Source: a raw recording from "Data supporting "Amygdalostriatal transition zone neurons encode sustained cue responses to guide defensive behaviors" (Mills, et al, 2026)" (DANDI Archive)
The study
The amygdalostriatal transition zone (ASt) lies between the amygdala and the tail of the striatum and contains neurons expressing Drd1a or Drd2. The authors image either population in freely moving mice during tasks with reward and shock tones, unpaired tones or contextual fear, asking how ASt neurons represent threat and reward cues and how this relates to defensive behaviour.

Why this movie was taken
One of many routine trials (imaged trial 6 of 30), not chosen for its content. Male Drd1a-Cre mouse K008, trained on a reward tone and a shock tone; one-photon head-mounted Miniscope. The calcium indicator (unnamed) brightens when a neuron is active. Left: fluorescence, mostly out-of-focus glow. Right: local change from each pixel's baseline (30th percentile of the clip), smoothed, diffuse background subtracted; active cells are bright spots, paired light and dark edges residual motion. 140 frames, 0 to 28.07 s, about 0.2 s apart, each averaging 3 raw frames; motion-corrected by the authors; fixed contrast; scale not recorded. Reward tone starts at 7.3 s (nominally 10 s); mouse in reward port 0.0-1.2, 8.7-13.7 and 26.4-28.1 s. Reward delivery is not logged; the mouse is not shown.

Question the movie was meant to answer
Does the activity of Drd1a-expressing ASt neurons change around the reward tone or port visits and, if so, in which cells and when?

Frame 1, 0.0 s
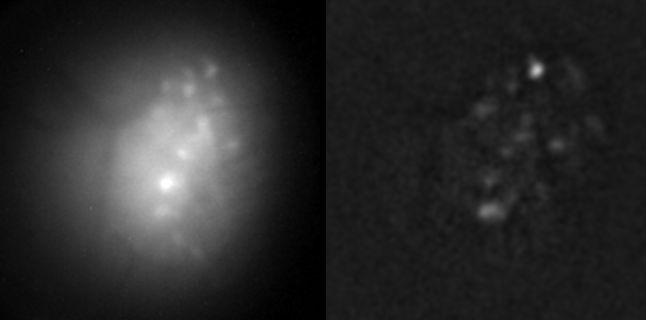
The cells here are Drd1a-expressing neurons of the amygdalostriatal transition zone, most of them probably GABAergic, striatal-type spiny projection neurons. In striatum generally, such cells rest at hyperpolarized potentials and fire sparsely, when enough excitatory cortical and thalamic input converges. Dopamine acting on D1 receptors raises cAMP and can strengthen responses to that drive. Spiking opens voltage-gated calcium channels, and the indicator reports the calcium rise, outlasting the spikes themselves. The trial asks whether a learned reward tone, or entering and leaving the port, recruits these neurons together, in subsets, or not at all.

At this moment the mouse is in the reward port, before the tone, and activity is sparse. One neuron at the edge of the labelled cluster is clearly above its own baseline, and a broader source at the opposite end, perhaps two adjacent cells, is moderately active. Several others are only weakly elevated. The neuron brightest in raw fluorescence barely registers in the change map, so its brightness is mostly standing signal, from strong indicator expression, good focus or sustained calcium, rather than a new transient. One frame cannot show whether the active cells are responding to the port or firing spontaneously, possibly on the decay of earlier activity.

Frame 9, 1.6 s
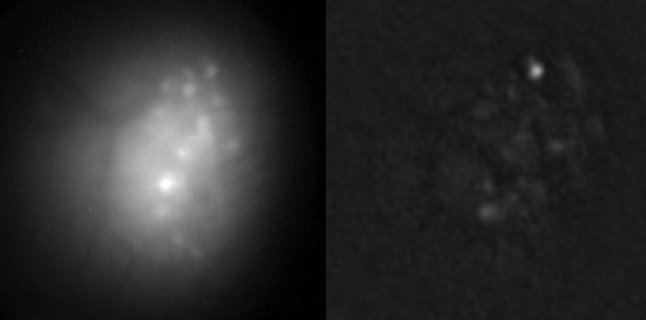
Most of the Drd1a neurons that were weakly active are falling quiet, while the neuron at the cluster's edge stays well above its baseline, about 15% dimmer. The broad source at the opposite end loses about half its signal, as do the faint cells between, and no new cell lights up. This smooth decline supports the earlier suggestion that many signals were the tail of activity before the clip. With few new spikes, pumps in the plasma membrane and endoplasmic reticulum would clear calcium, and the indicator would release it over about a second or two. The edge neuron is probably still firing, or is clearing a larger calcium load slowly.

The fading of the cells is already visible by 0.6 to 0.8 s, before the mouse leaves the port at 1.2 s, and exit brings no abrupt change. Leaving therefore did not start the decline, though the end of an earlier port-related response remains possible. The diffuse glow over the whole field rises by about 1% to 0.4 to 0.6 s, while the mouse is still in the port, then loses about 3% by 1.6 s. A rise followed by a fall is not simple bleaching; it could be out-of-focus neuropil activity, blood flow or illumination.

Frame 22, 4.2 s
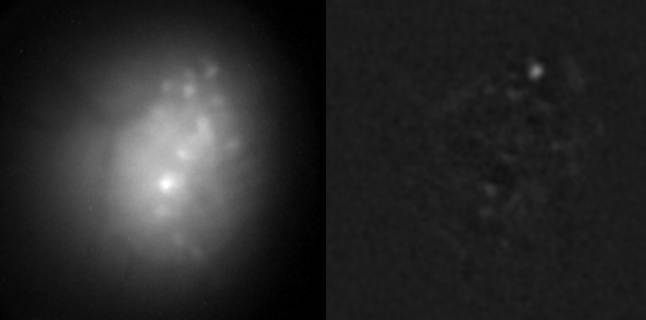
The Drd1a population is settling into a quiet state before the tone, with one neuron as the exception. The broad source at the far end loses most of its remaining signal by about 3.4 s, and the weakly elevated cells between sink to near baseline, as expected if calcium is being cleared with little new spiking.

The edge neuron dims only modestly and is still clearly elevated at 4.2 s, 3 s after port exit. A fast indicator would normally have lost most of a single transient by now, so continued low-rate firing under persistent excitatory input seems more likely than slow clearance alone, though the unnamed indicator's kinetics leave this open. Its activity is therefore not confined to port occupancy.

The faint spot that appears beside the brightest raw neuron at 3.8 s is paired with a dark patch, so it is better read as residual motion than as a newly recruited cell. This near-silence is a useful reference for the tone at 7.3 s.

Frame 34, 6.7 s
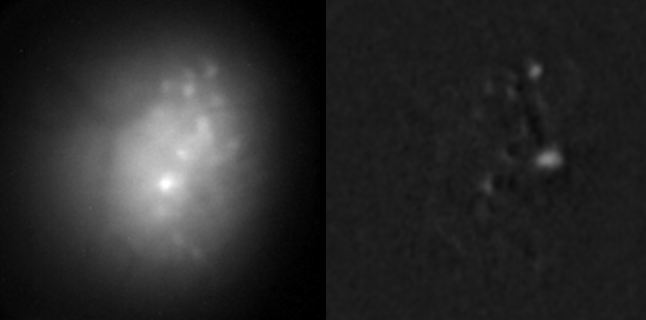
One Drd1a neuron, or a tight pair, on the flank of the cluster switches on abruptly: it is indistinct from background at 6.3 s and among the strongest signals by 6.7 s. A rise this fast suggests a burst of spikes opening voltage-gated calcium channels, probably as converging excitatory input pushes the cell past threshold. It precedes the logged tone by about 0.6 s and port entry by 2 s, so neither can have triggered it. Body tracking records no displacement of the mouse from 4.2 to 7.0 s, so locomotion is an unlikely cause; spontaneous or anticipatory activity, or a head movement, remains possible. Paired light and dark edges around other cells show that the tissue shifted slightly at the same moment, but this signal has no equally strong dark partner, so motion alone is unlikely to explain it.

A cell near the far end shows a small, abrupt rise at 5.0 s that fades by 6.3 s, probably a brief, weak transient. The edge neuron keeps dimming slowly. The population is thus quiet before the tone, but not silent.

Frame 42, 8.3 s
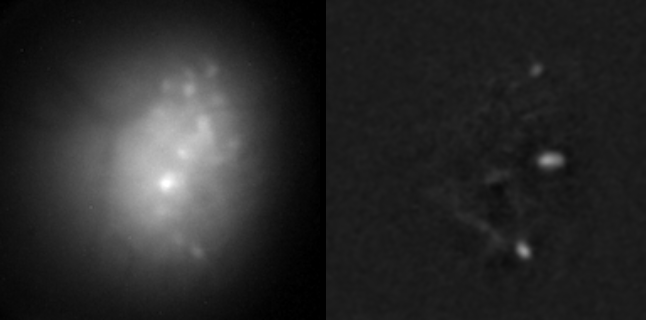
A second Drd1a neuron, at the far end of the cluster, is recruited after the tone starts: in raw fluorescence its soma is at baseline at 7.9 s, barely above it at 8.1 s and clearly bright by 8.3 s. It probably fires a burst that lets calcium in. The rise begins about 0.8 s after tone onset and before port entry at 8.7 s, so it could reflect the cue, the approach to the port or chance; one trial cannot separate these. The faint streak leading toward it may be a neurite, but tissue motion at 8.3 s makes that uncertain.

The flank neuron peaks around tone onset, then fades smoothly to roughly half by 8.3 s, as if its burst ended and calcium is being cleared. The tone evokes no second rise in it. That halving in about 1 s supports continued firing in the edge neuron, whose signal has so far taken about 5 s to halve. Most other neurons stay quiet, so there is no population-wide tone response so far.

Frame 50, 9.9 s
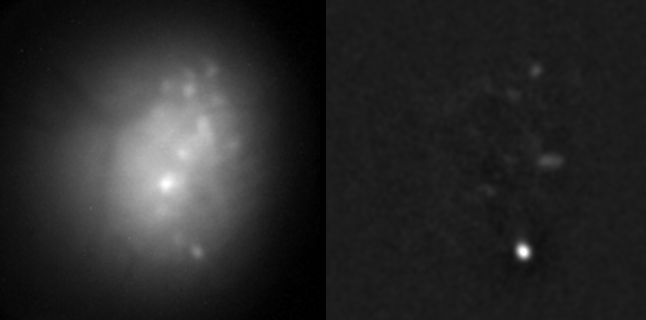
The far-end Drd1a neuron's burst runs across port entry and then ends, leaving calcium clearance to dominate. Its raw fluorescence climbs from 8.3 s to a peak at about 9.1 s, across entry at 8.7 s, and has lost about 30% of that peak by 9.9 s, which the saturated change map hides. Because calcium accumulates faster than it is cleared during a burst, a rise lasting about 0.8 s suggests repeated spiking rather than one brief volley. The fall from 9.1 s is smooth and would halve the signal in about 1.6 s, so firing probably slowed sharply within half a second of entry. Entry did not start this response and did not sustain it for long, although it could have prolonged the last part of the rise.

The flank neuron keeps clearing calcium without a new rise, and the edge neuron stays weakly active. No other cell clearly joins, so tone plus entry engages at most one cell strongly here.

The streak I considered a neurite vanishes by 9.7 s along with the dark patch beside the brightest raw neuron, while the far-end soma stays bright; it was therefore more likely displaced tissue, perhaps a vessel edge.

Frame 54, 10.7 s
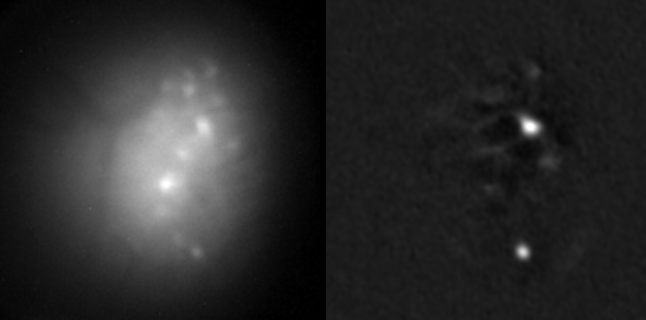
A third Drd1a neuron, lying between the edge and flank neurons, is recruited while the mouse is in the port. It is near baseline at 10.1 s, faint at 10.3 s, and among the strongest signals by 10.7 s, with matching brightening in raw fluorescence. The stepwise climb suggests repeated spikes adding calcium faster than it is cleared. Its onset, about 3 s after the tone and 1.6 s after entry, makes an immediate response to either unlikely; reward consumption, delayed input or spontaneous firing could all explain it. Its tapered outline may include a proximal dendrite or a neighbouring cell.

The far-end neuron fades steadily as the new one rises, so its firing is probably slowing and clearance is winning. The two cells overlap but peak at different times, which favours staggered recruitment over a shared population volley. The edge and flank neurons also keep dimming. The dark surround and streaks near the new cell probably reflect background subtraction and tissue motion, and are not evidence of inhibited neighbours.

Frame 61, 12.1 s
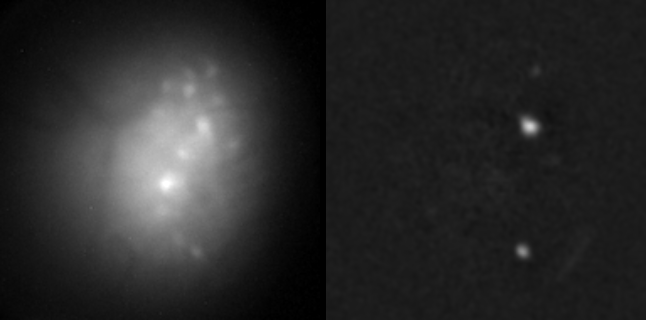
The third Drd1a neuron's burst is ending, and calcium clearance now dominates in every active cell. This neuron stays near its peak until about 10.9 to 11.1 s, then dims smoothly through 12.1 s without another rise. The far-end neuron continues its earlier decline, the flank neuron is almost back to baseline, and the edge neuron is only faintly elevated. No further cell is recruited. Because the mouse is still in the port and the tone is nominally still on, neither strong response simply tracks port occupancy or tone duration; both look more like transient bursts.

The three burst cells halve their signal in about 1 to 1.8 s, whereas the edge neuron took about 5 s to halve throughout the first 10 s and only since then has begun to fade faster. That contrast favours continued, slowly waning firing in the edge neuron until about 10 s, unless that one cell clears calcium unusually slowly.

The dark surround and streaks disappear by 11.7 s while the third neuron remains bright, so they were mainly tissue motion rather than its neurites or inhibited neighbours.

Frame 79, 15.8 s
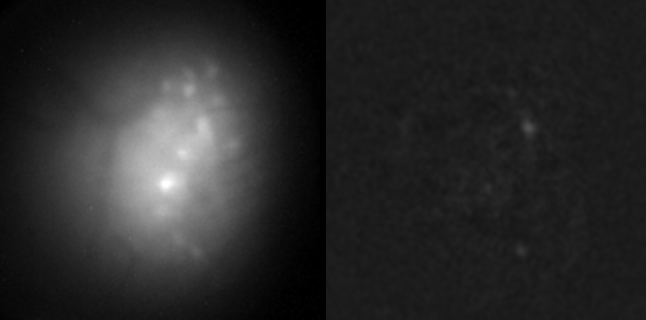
The two strongly recruited Drd1a neurons are returning to rest, and the population is again almost as quiet as before the tone. The third neuron and the far-end neuron dim together and smoothly, each losing roughly half its remaining signal every 1.6 to 2 s, and both are only faintly above baseline by 15.8 s. Such similar, uninterrupted declines in cells that fired at different times are best explained by shared calcium-clearance and indicator kinetics with few new spikes, though gradually tapering firing could look alike. They set a clearance time for this tissue that the edge neuron's earlier fade exceeded two- to threefold; that neuron has now sunk into the background.

Port exit at 13.7 s neither speeds nor interrupts the decline and recruits no visible cell, matching the first exit. The tone is nominally still on, so its continued presence does not sustain firing in these neurons. Inhibition could be holding them silent, but calcium signals near baseline cannot distinguish that from loss of excitatory drive.

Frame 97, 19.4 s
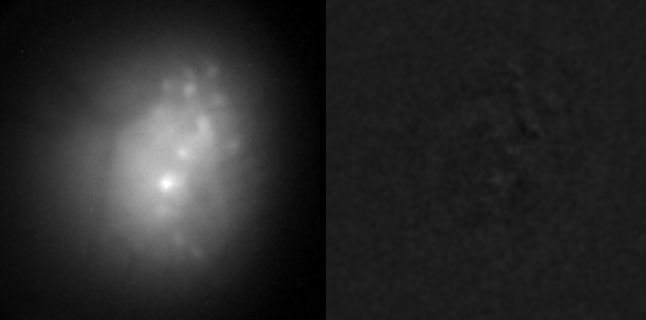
The Drd1a population finishes returning to rest: the far-end and third neurons lose their last visible calcium signal without firing another detectable burst. Both are still faintly elevated at 16.4 s, weaker at 17.0 s and almost indistinguishable from baseline by 17.6 s, about 8.5 and 6.7 s after their respective peaks. A smooth fade in both fits the end of calcium clearance, so neither cell appears to be held in a lasting active state after the port visit.

The tone nominally ends at 17.3 s, and no neuron visibly switches on in the following 2 s, so its offset evokes no clear response here. Isolated spikes or a fall below an already low firing rate could escape detection. The paired light and dark edges around several cells, clearest at 18.2 s, are slight tissue motion; the tracked body is almost still then, so a small head movement is likelier than locomotion. The brightest raw neuron stays bright without a matching transient, which supports the earlier reading of a standing signal.

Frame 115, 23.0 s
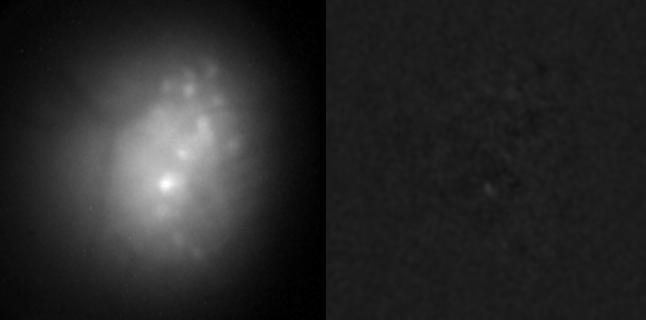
The Drd1a population stays near rest after the tone, with no convincing new burst in any cell and none of the three earlier strong responders reactivating. The mouse is out of the port, so this interval offers a second quiet baseline before the next entry at 26.4 s. The excitatory drive reaching these neurons is probably too weak or scattered to make them fire in bursts, although single spikes could go undetected.

A faint signal appears beside the brightest raw neuron at 20.0 s and lasts to 23.0 s, while weaker ones flank two other standing-bright neurons and have mostly faded by 23.0 s. All lie on the same side of their cells, and the first has a dark partner at 20.0 s, so a small, sustained tissue shift explains them better than shared firing. Weak activity in the brightest neuron cannot be excluded, because its signal outlasts the others.

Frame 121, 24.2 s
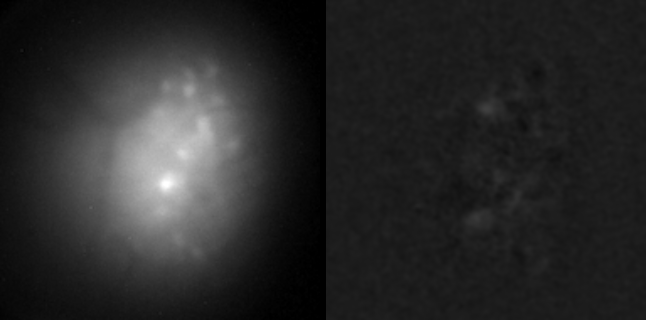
The Drd1a population may be just leaving its quiet baseline, with two weak signals appearing together at 24.2 s. One lies beside the group of standing-bright neurons and the other just beyond the brightest raw neuron. Both are broad and lack an equally strong dark partner, so they could be slightly out-of-focus cells beginning to spike. Raw fluorescence has risen only slightly at each site, but by clearly more than its earlier fluctuation and without measurable displacement of the tissue, so a calcium rise is already the better reading. The change map blends adjacent frames, so the texture it shows across the cluster need not belong to this instant. Only persistence or a smooth decay would confirm calcium transients. The mouse is still 2.2 s from port entry and its tracked body is nearly still, so neither entry nor locomotion can be the trigger.

The faint signal beside the brightest neuron persists through 24.0 s, then vanishes within 0.2 s, as does a spot that had grown near the standing-bright group since 23.6 s. The earlier bursts took seconds to clear, so such abrupt losses favour displacement over calcium clearance. This weakens the possibility that the brightest neuron was active.

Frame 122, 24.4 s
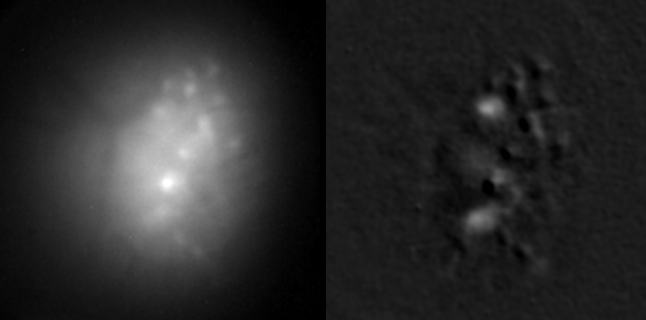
Two Drd1a neurons, or small groups of neurons, are now switching on together. The two signals that were faint at 24.2 s strengthen severalfold in the same places by 24.4 s, and both sites also brighten in raw fluorescence. This supports near-synchronous bursts letting in calcium. Unlike the staggered responses around the tone, these cells rise within the same 0.2 s, so they probably share an excitatory input, though coincidence is possible.

The standing-bright neurons develop sharp dark and light pairs at the same moment, showing that the tissue has begun to shift. When that sideways shift is undone, both sources remain at full strength and most standing-bright neurons keep their brightness, so lateral motion does not explain the rise, though a local focus change could still contribute until a slow decay is seen. Body tracking records no locomotion in this period, so running is unlikely to be the drive; a head movement, which tracking would miss, or preparation for the coming approach is plausible. The tone's nominal end is 7 s past and port entry is still 2 s away, so neither is an immediate trigger.

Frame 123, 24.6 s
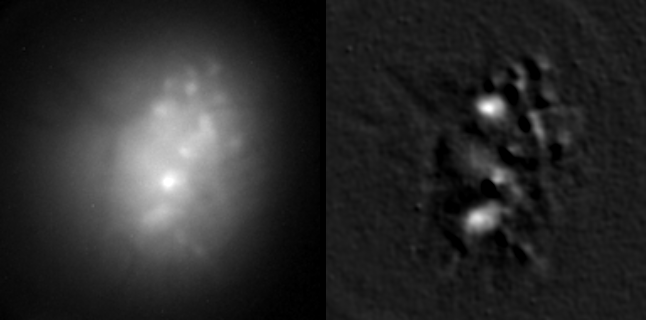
The same two Drd1a neurons, or small groups, keep loading with calcium in parallel. Both raw signals about double from 24.4 to 24.6 s, in place and with their outlines kept. A climb spanning at least 0.4 s suggests repeated spikes adding calcium faster than it is cleared, though slow indicator kinetics could stretch a shorter volley. Their matched rise strengthens the case for a shared excitatory input. The tracked body is still and port entry is 1.8 s away, so any behavioural link would be to a head movement or to preparing the approach.

Tissue displacement more than doubles over the same 0.2 s: the brightest raw neuron shifts and its light and dark pair intensifies, so the signal beside it is not evidence of firing. The two sources survive when the displacement is undone, but a focus change could still inflate their size. The dark patches come from displacement and background subtraction, and do not show inhibited neighbours.

The diffuse glow also rises, by about 7% over the centre of the labelled tissue and 2 to 3% near most of the lens margin, with a broad haze between the two sources. The change map largely subtracts this. Neuropil or deeper cells could contribute, as could scattered light from the two sources or an optical change with the shift.

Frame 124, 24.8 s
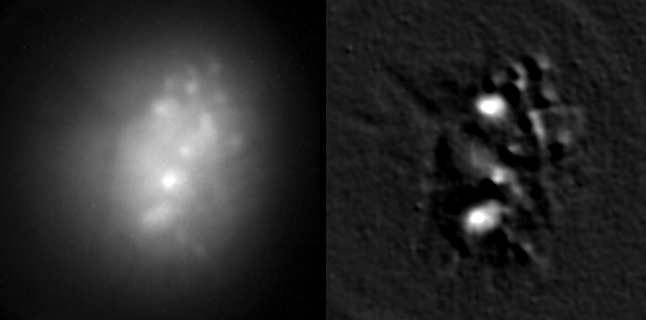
The two co-active Drd1a neurons, or small groups, are still gaining calcium, so their spiking probably continues to outpace clearance 1.6 s before port entry. Both brighten again, more slowly than in the previous step, and their cores now saturate the change map; the climb has lasted about 0.6 s. Their continued parallel rise again favours shared excitatory input, although slow indicator kinetics could prolong the effect of a shorter volley.

Tissue displacement keeps growing alongside them, by about a third over this interval, so the timing alone does not separate calcium from a focus change. Two other observations favour calcium: the sources stay equally clear when the sideways shift is undone, and most standing-bright neurons lose only a few per cent of their brightness instead of gaining. A slow decay would still be the decisive test. The source beyond the brightest raw neuron has a strong core and a dimmer lobe, which could be a neighbouring cell or a proximal dendrite. The spot beside the brightest neuron also strengthens, but its dark partner enlarges too, so it still reads as displacement. The diffuse glow reaches about 8% above its earlier level at the centre, but no additional neuron clearly joins.

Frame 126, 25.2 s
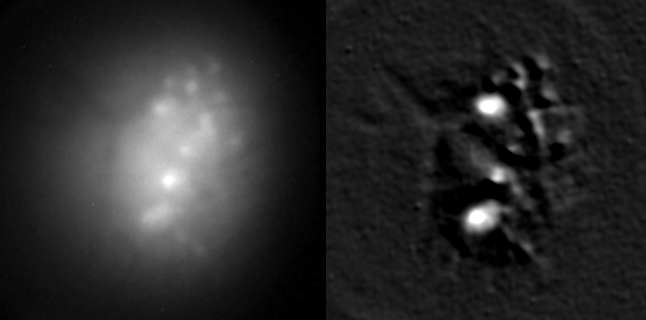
The two co-active Drd1a neurons, or small groups, pass the top of their calcium rise: both peak in raw fluorescence at about 25.0 s, 0.8 s after onset, and are already 8% lower by 25.2 s. Clearance has therefore just overtaken influx as firing tapers, although the saturated change map still shows wide cores. Their shared turning point, within one frame, extends the parallel of the rise and again favours a common, time-limited input.

The tissue reaches its greatest displacement at the same time, so the first step down could be partly optical; the test that would best exclude a focus shift is a decay that outlasts the displacement. The two signals have now lasted about 1 s without losing shape, and port entry is still 1.2 s away, so any link to the port would have to be anticipatory. The haze between them and the field-wide glow drop by a third or more within 0.4 s, faster than any soma has cleared calcium here, so they look more like an optical or neuropil change than recruited cell bodies. The spot beside the brightest raw neuron and the surrounding dark patches persist, as expected while the tissue remains displaced.

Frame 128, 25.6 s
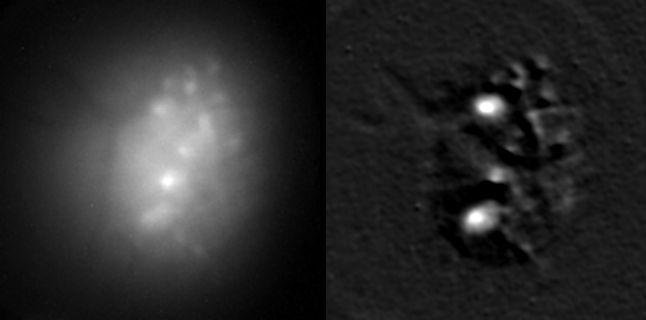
The two co-active Drd1a neurons, or small groups, are now clearly clearing calcium: each has lost about a quarter of its 25.0 s peak by 25.6 s, while staying strong and in place. Their matched turnover again favours a shared, time-limited input. It came about 1.4 s before port entry, while the tracked body was still, so the main drive passed before the mouse arrived and apparently before most of its run. That ordering allows preparation or anticipation, but not a response to locomotion or arrival.

The tissue is returning to position over the same interval, faster than the two signals fade: displacement falls by about 40%, and the spot beside the brightest raw neuron and many light and dark pairs weaken with it. The slower fade of the sources is what calcium clearance would give. The broad haze between the two sources has almost gone.

A faint, diffuse rise on the flank has grown steadily since about 25.2 s and now stands well above its earlier fluctuation. It is weak and has no clear soma, so it could be a neuron beginning to spike slowly or a process drifting into focus.

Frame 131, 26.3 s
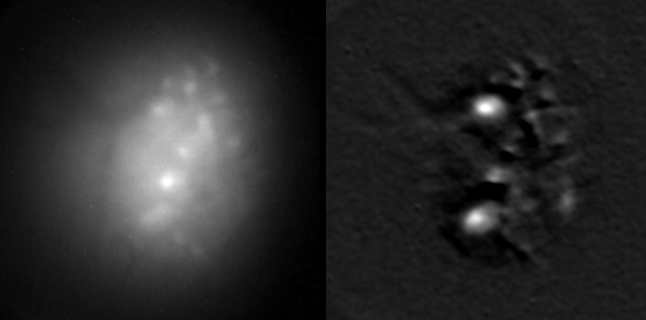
The two co-active Drd1a neurons, or small groups, continue calcium clearance up to port entry at 26.4 s, so their firing has probably slowed in both. The source beyond the brightest raw neuron fades somewhat faster: by 26.3 s it has lost about 43% of its peak, against about a third in the other. Their declines are therefore less matched than their rises, perhaps because one cell keeps firing longer or clears calcium more slowly. Both decay at the 1.4 to 2 s half-times of most earlier bursts, while the tissue is still returning to position, which favours clearance over refocusing.

The faint rise on the flank now condenses into a small, compact spot that strengthens through 26.1 to 26.3 s without a matching dark partner. It has climbed steadily since about 25.2 s, roughly 1 s after the pair began, and over about 1 s, more slowly than the somatic bursts seen earlier. It may be another neuron spiking at a modest rate. Average body speed from 25.2 to 26.6 s is the highest of the clip, so the rise accompanies the approach to the port and could be locomotor or anticipatory; entry cannot have triggered it.

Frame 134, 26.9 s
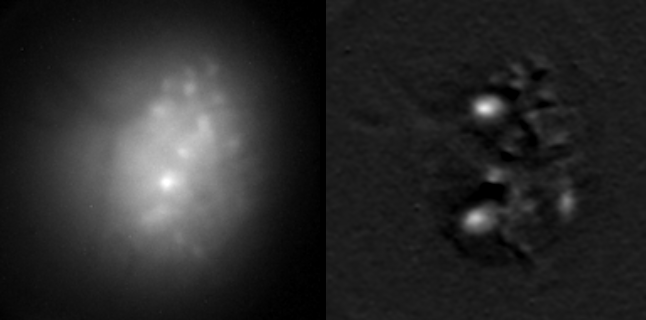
Port entry at 26.4 s brings no abrupt change in the Drd1a population: the two co-active neurons, or small groups, keep clearing calcium, and neither shows a second rise. Both dim smoothly in place through 26.9 s, the one beyond the brightest raw neuron still being the fainter, while the other's core has now almost left saturation. The dimming has continued for more than 1 s without loss of shape, as expected of calcium clearance after a burst. That makes a focus shift a weaker explanation for the original rise, though some displacement pairs are still relaxing.

The small flank source strengthens slightly and sharpens across entry while those pairs and the spot beside the brightest neuron fade. This opposite trend supports weak spiking in a separate neuron, although its raw fluorescence shows no distinct soma. Its rise began before entry, so entry could at most prolong it. No other neuron clearly joins within 0.5 s of entry, but a later response remains possible.

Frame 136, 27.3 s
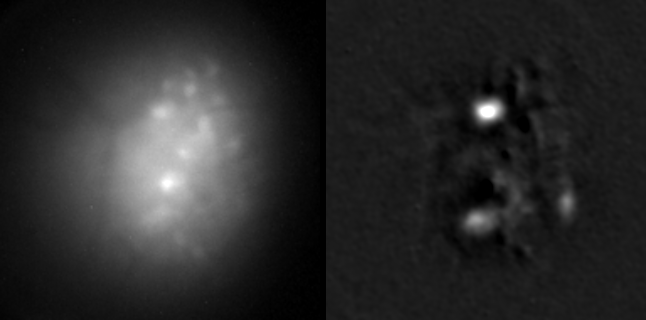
One of the two co-active Drd1a neurons, the one beside the standing-bright group, appears to fire a second burst about 0.8 s after port entry, while its partner keeps clearing calcium. Its raw signal is still falling at 27.1 s, then more than doubles by 27.3 s, already exceeding its first peak, and a distinct soma brightens at the site. The partner dims throughout, so the two cells, coupled during the first rise, now separate: any input they shared earlier is probably not driving this event. Port arrival, reward consumption or spontaneous firing could explain it.

The tissue shifts again at 27.3 s: the spot beside the brightest raw neuron vanishes, confirming displacement, and other light and dark pairs rearrange. Even with that shift undone, the rebrightened source sits slightly away from its earlier centre, by much less than its own width, and looks more compact, so an overlapping neighbour remains possible until the signal persists or decays slowly. The flank source continues its slow climb with no step at entry, so it shows no entry-evoked burst.

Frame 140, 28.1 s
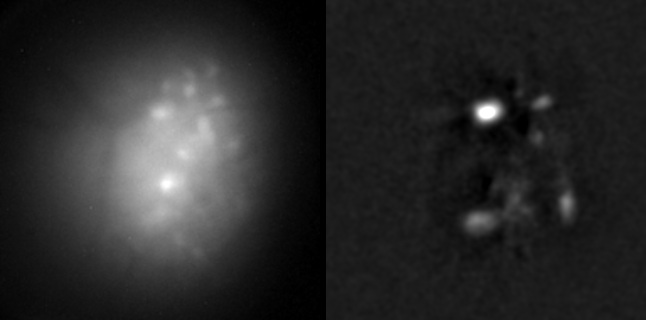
The Drd1a neuron beside the standing-bright group completes its second calcium rise, which makes a real second burst after port entry likely. Its raw signal peaks at about 27.5 s, roughly 1.6 times its first peak, then loses nearly 30% by 28.1 s while holding position, even as the tissue returns to register. A rise this steep and large, in place and followed by smooth decay, makes refocusing less likely, though an overlapping neighbour could still be the source. Its former partner keeps clearing calcium without a second rise, so the two remain uncoupled.

Another neuron among the standing-bright cells is probably starting to spike: its signal is faint at 27.9 s and stronger by 28.1 s, when its soma is more than a third brighter in raw fluorescence than before. It comes about 1.5 s after entry, but the clip ends before persistence can be tested. A weaker spot nearby stops growing and may be residual motion. The flank source holds steady although the displacement that accompanied its early rise has almost gone, which favours real activity there.

Across this trial, Drd1a activity is sparse and staggered apart from one co-active pair, and no cell reliably follows tone or port. Whether any response is cue- or reward-linked needs repeated trials.

